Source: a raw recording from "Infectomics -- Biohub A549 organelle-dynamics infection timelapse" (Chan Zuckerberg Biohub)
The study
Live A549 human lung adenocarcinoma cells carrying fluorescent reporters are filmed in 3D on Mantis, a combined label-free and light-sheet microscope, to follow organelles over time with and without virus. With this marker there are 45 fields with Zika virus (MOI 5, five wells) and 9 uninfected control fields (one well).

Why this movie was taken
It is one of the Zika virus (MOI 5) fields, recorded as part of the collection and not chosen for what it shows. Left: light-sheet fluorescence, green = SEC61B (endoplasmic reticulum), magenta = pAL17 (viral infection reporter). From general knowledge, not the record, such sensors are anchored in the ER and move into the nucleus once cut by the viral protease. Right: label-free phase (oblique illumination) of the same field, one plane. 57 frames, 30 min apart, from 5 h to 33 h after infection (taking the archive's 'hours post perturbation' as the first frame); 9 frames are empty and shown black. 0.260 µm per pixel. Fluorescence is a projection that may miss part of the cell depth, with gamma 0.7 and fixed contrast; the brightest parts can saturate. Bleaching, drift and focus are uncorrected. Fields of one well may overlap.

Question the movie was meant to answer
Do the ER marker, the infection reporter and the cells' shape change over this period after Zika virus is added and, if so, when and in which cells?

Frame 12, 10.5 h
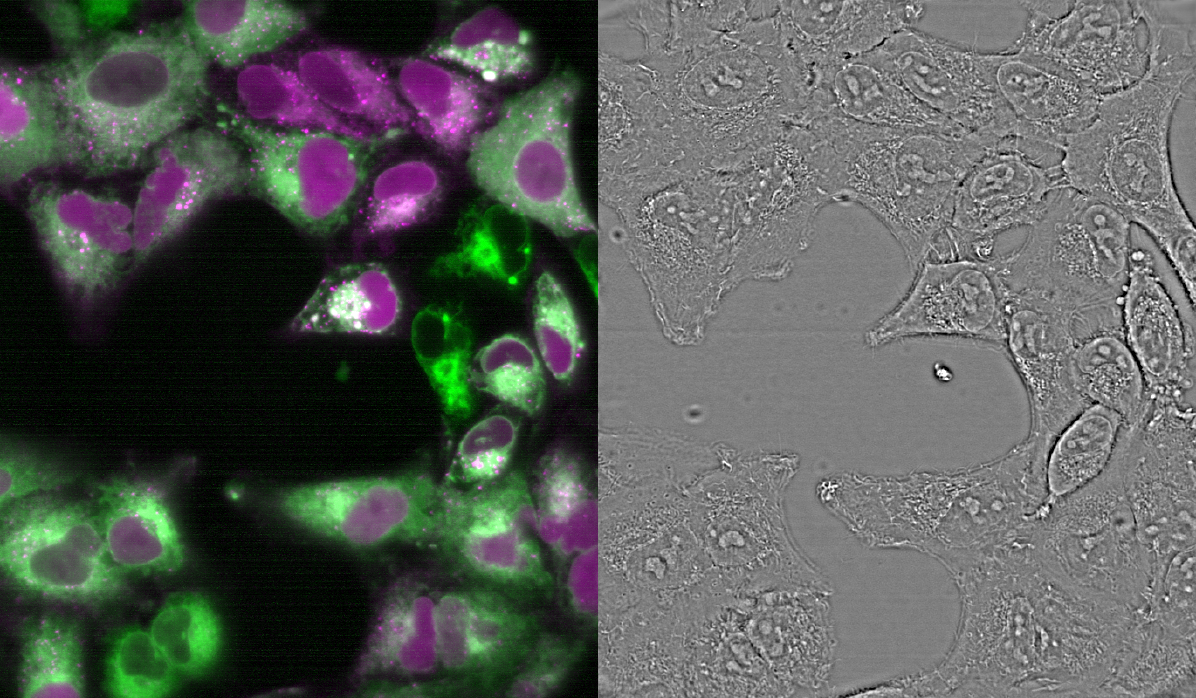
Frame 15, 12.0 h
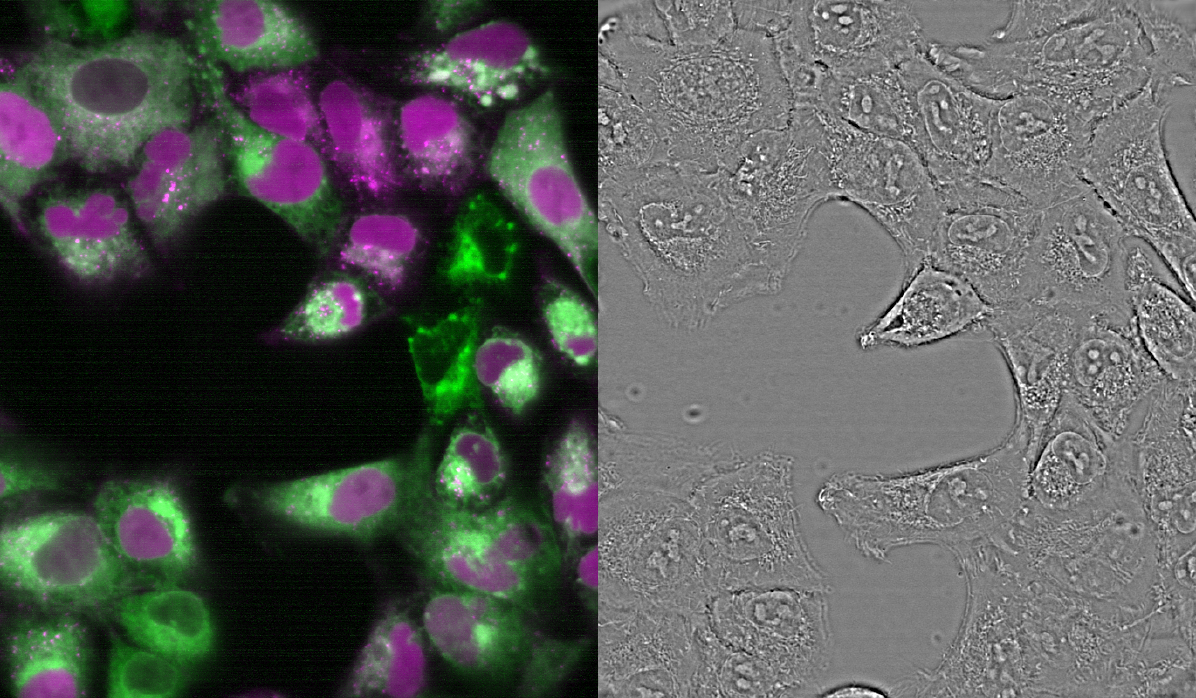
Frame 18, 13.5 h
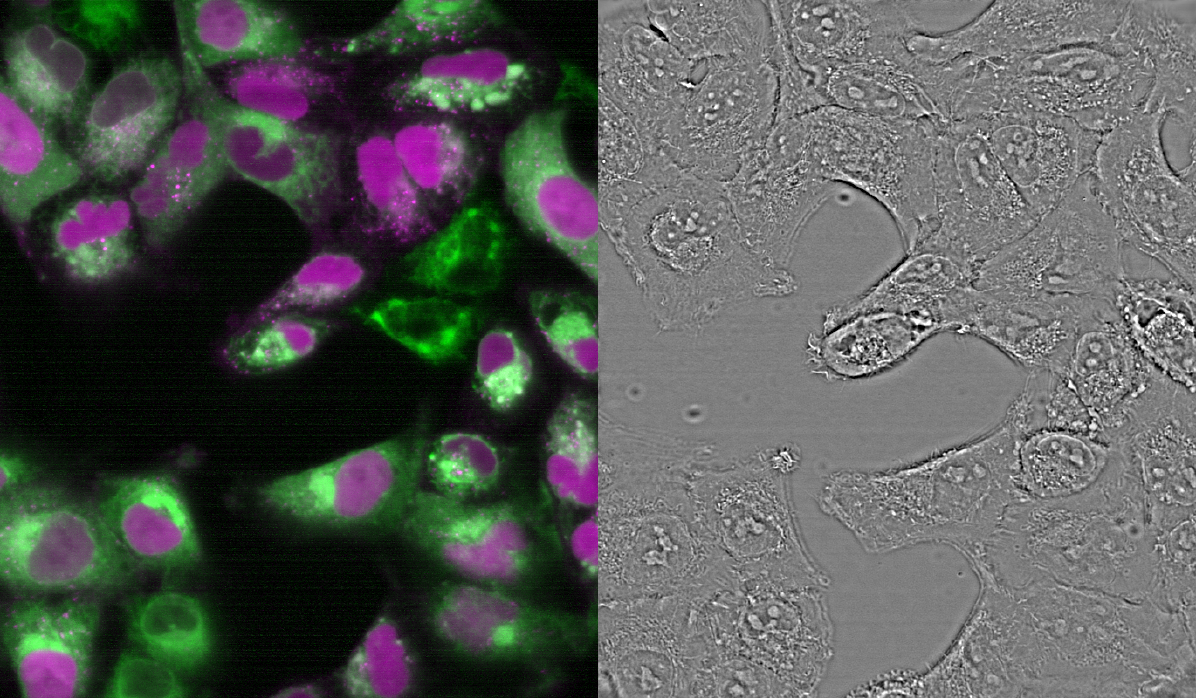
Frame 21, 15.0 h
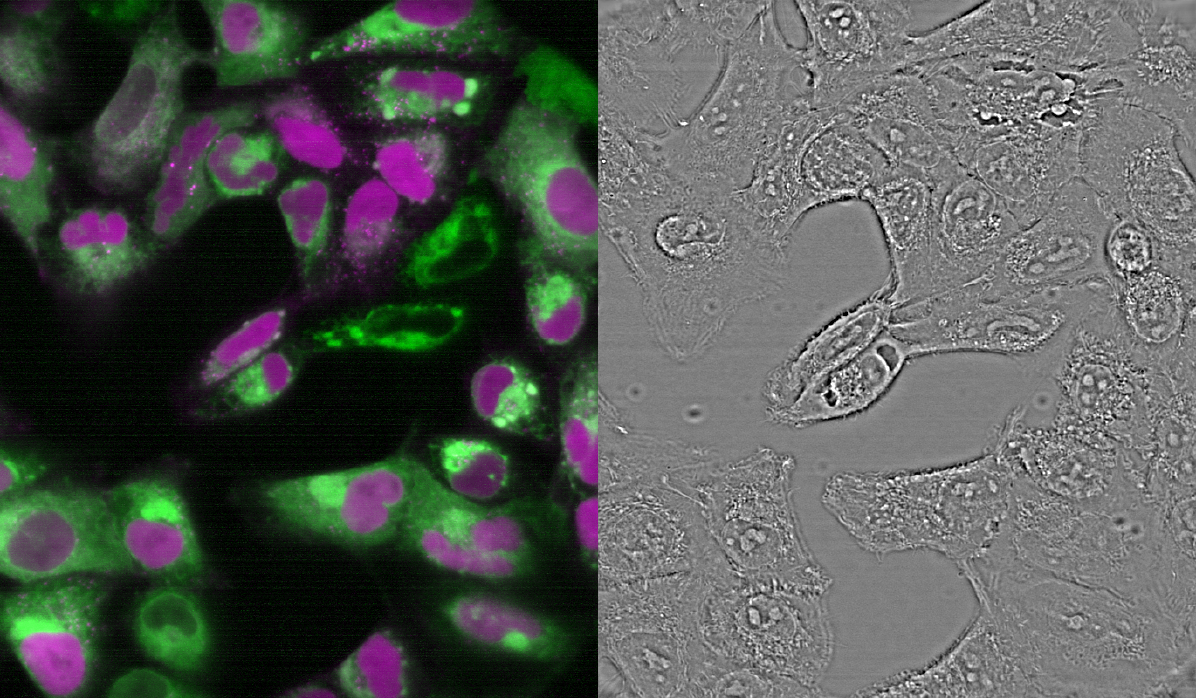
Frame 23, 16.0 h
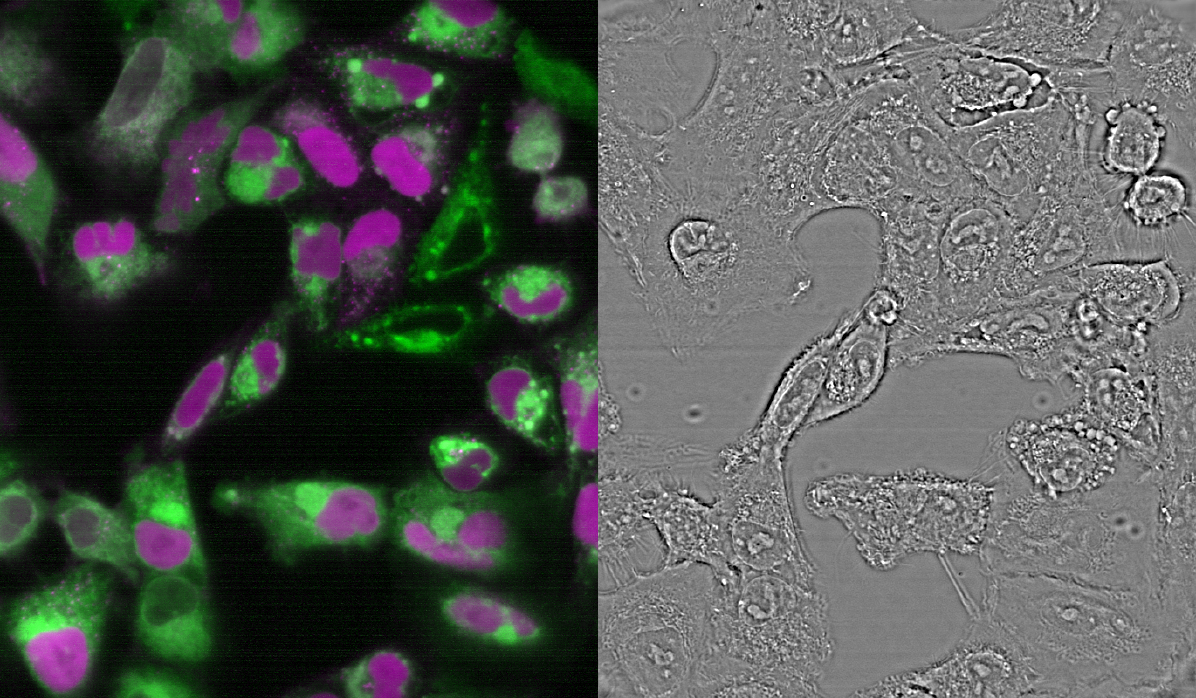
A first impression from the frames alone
Compacted ER first holds both reporters, then loses pAL17 while SEC61B stays: compaction appears to precede full cleavage. Seen: when SEC61B first collects into globules and a perinuclear mass (10.5-12 h), pAL17 overlaps it strongly. The same structures keep strong SEC61B but show little pAL17 by about 14.5-18 h, while the nuclei stay pAL17-positive. Inference: intact ER-anchored reporter is gathered with the ER and then cut inside the mass, so each cell yields an order of events and a local cleavage rate. The ER pAL17-to-SEC61B ratio may report infection more cleanly than nuclear brightness, which starts from a baseline pool. Faster bleaching or lower synthesis of pAL17, or rising SEC61B, could mimic part of this.

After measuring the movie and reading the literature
Infection sensor drains from Zika-clumped ER
In Zika-infected lung cells the infection sensor's glow fades from the clumped endoplasmic reticulum over several hours, but it fades from the spread-out membrane too, and these movies cannot show that clumping comes first or that the cutting happens inside the clumps.

Two tests the claim needs could not be run: a non-cleavable sensor or inhibitor, and unclipped 3D data. A third, the order of events, was run and failed its control.

Flaviviruses gather ER beside the nucleus, and cleavable sensors move their fluorophore from ER to nucleus when the protease cuts. The first reader joined these: ER clumps with intact sensor, which is then cut inside the clump.

The observation holds. In 4 of 4 Zika fields pAL17/SEC61B in bright ER roughly halved from f10 to f27; in 0 of 2 uninfected fields, from one well, did it. In the tapered cell the ratio fell from 0.83 to 0.22; in the top cell, globules fell from 0.67-0.83 to 0.27 after visibly carrying both colours. Among eight further tracked cells the ratio fell in all, but only six fell clearly beyond all three control cells, which fell too (x0.54-0.89). Bleed-through is about 1%. Early ratios are overestimated because SEC61B is clipped in six of eight tracked cells and in the tapered cell, and some early overlap is puncta present in controls.

'Compaction precedes cleavage' is not established. The half-time order was found in 8 of 8 infected cells, and equally in 3 of 3 control cells that do not compact; sustained compaction gain was seen in 3 of 8. What remains is the visual sequence in two named cells.

'Cut inside the mass' is not supported. ER outside the mass lost sensor in 8 of 8 cells, proportionally more than the mass in 5 and less in 3. In T3 and T4 the mass seemed to keep sensor longer, but clipping and recent division could cause that. Membrane continuity would hide local rates in any case.

Cleavage is the likeliest cause, about 75%, because the loss follows infection and nuclei brighten at least 1.4-fold in 4 of 8 tracked cells and in the tapered cell. In the other four the gain is 1.10-1.23-fold, and one control reached 1.33-fold, so reduced synthesis may contribute much.

Projection could stack compacted ER and nuclei in one line of sight, altering ratios and apparent compaction; gamma and clipping distort early values. None of these explains the difference between infected and control fields, which share display settings. 

The record has no paper. FlavER (PMC9640912) already follows reporter release with perinuclear ER increase in single dengue-infected cells; PMC5850402 does the sensor part in Zika-infected A549; PMC10754076 films Zika ER clusters. The only addition is watching sensor leave individual ER masses, and its order and site remain open.

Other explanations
(a) Bleaching: contributes. Control cells fall to x0.54-0.89, but control fields hold or rise by f27 while Zika fields halve. Main cause 5-10%.
(b) Reduced synthesis or faster turnover of pAL17 than SEC61B, without cleavage: cannot be excluded in the 4 of 8 cells with little absolute nuclear gain, and nuclear R later falls in most. Main cause 15%, contributor more likely than not.
(c) Rising SEC61B: against it, dense G falls in 8 of 8. Clipping makes the true G decline larger, and the early R/G overestimated. Under 5% as main cause.
(d) Faster cutting inside the mass: mixed measurements. Against: with a same-cell sector mask, periphery loses proportionally more than mass in 5 of 8 cells (S, T1, T2, U1, V1), mass more in 3 of 8 (T3, T4, U2); globules x0.37 or so versus other ER x0.45. For: an earlier ring mask gave a deeper fall in the mass in 8 of 8, but it included neighbours and nuclei. About 10%.
(e) Slower loss in the mass (shielding): in T3 and T4 the mass stays at 0.4-0.6 while the periphery has fallen to about 0.26. Both are post-division cells with clipped G in the mass until f18, which exaggerates this. About 10%.
(f) Division rounding or stacked ER as the cause of apparent compaction: possible in T3 and T4; sustained compaction gain is seen in only 3 of 8 (T1, T2, T4).
(g) Sensor-caused compaction: unlikely, SEC61B-only cells form globules too, by eye, not counted.

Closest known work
Nearest: PMC9640912 (FlavER; opened). Same: ER-anchored NLS reporter released by flavivirus protease with an ER marker, single-cell time-lapse, translocation from about 8 h and half-maximum about 14 h, nuclear reporter correlated with perinuclear ER intensity. Differs: dengue in U2OS, lumenal marker; plots nuclear reporter/ER, not reporter loss from ER masses. Captions of Figures 7 and 8 suggest closely related data.
PMC5850402 (passages read): same cell line and virus, cleavable sensor, nuclear signal from 9.5 h at MOI 10; no ER compaction order in the passages read.
PMC10754076 (passages read): Zika ER clusters with NS2B and NS3 merge and converge beside the nucleus, live, from about 16 h in HeLa; no cleavage sensor in the passages read.
PMC7708840 (abstract only) and PMC11203561 (abstract only): dense central ER in Zika; an ER-to-nucleus sensor for another viral protease.
Left as new: only the per-structure loss of sensor from SEC61B masses and globules, alongside loss from the rest of the ER.

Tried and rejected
Field-level mid-intensity ratio as peripheral ER: contaminated by nuclei. Ring mask for periphery: contaminated by neighbours and nuclei, replaced by a same-side, connected, nucleus-excluded sector; in that ring mask the periphery half-time came before or tied with the mass in 8 of 8, also not relied on. Half-time order: rejected as evidence because 3 of 3 controls pass it. First half-times were driven by lost tracks. Nuclear half-time came before compaction half-time in 3 of 8 (T1, T3, T4), T1 being unreliable. V2 (dies) and U3 (lost) dropped. Errors in my first draft corrected here: the lag is 1-4 h, not up to 5.5 h, and the nuclear/ER ratio does rise slightly in control C3 (0.50 to 0.58).

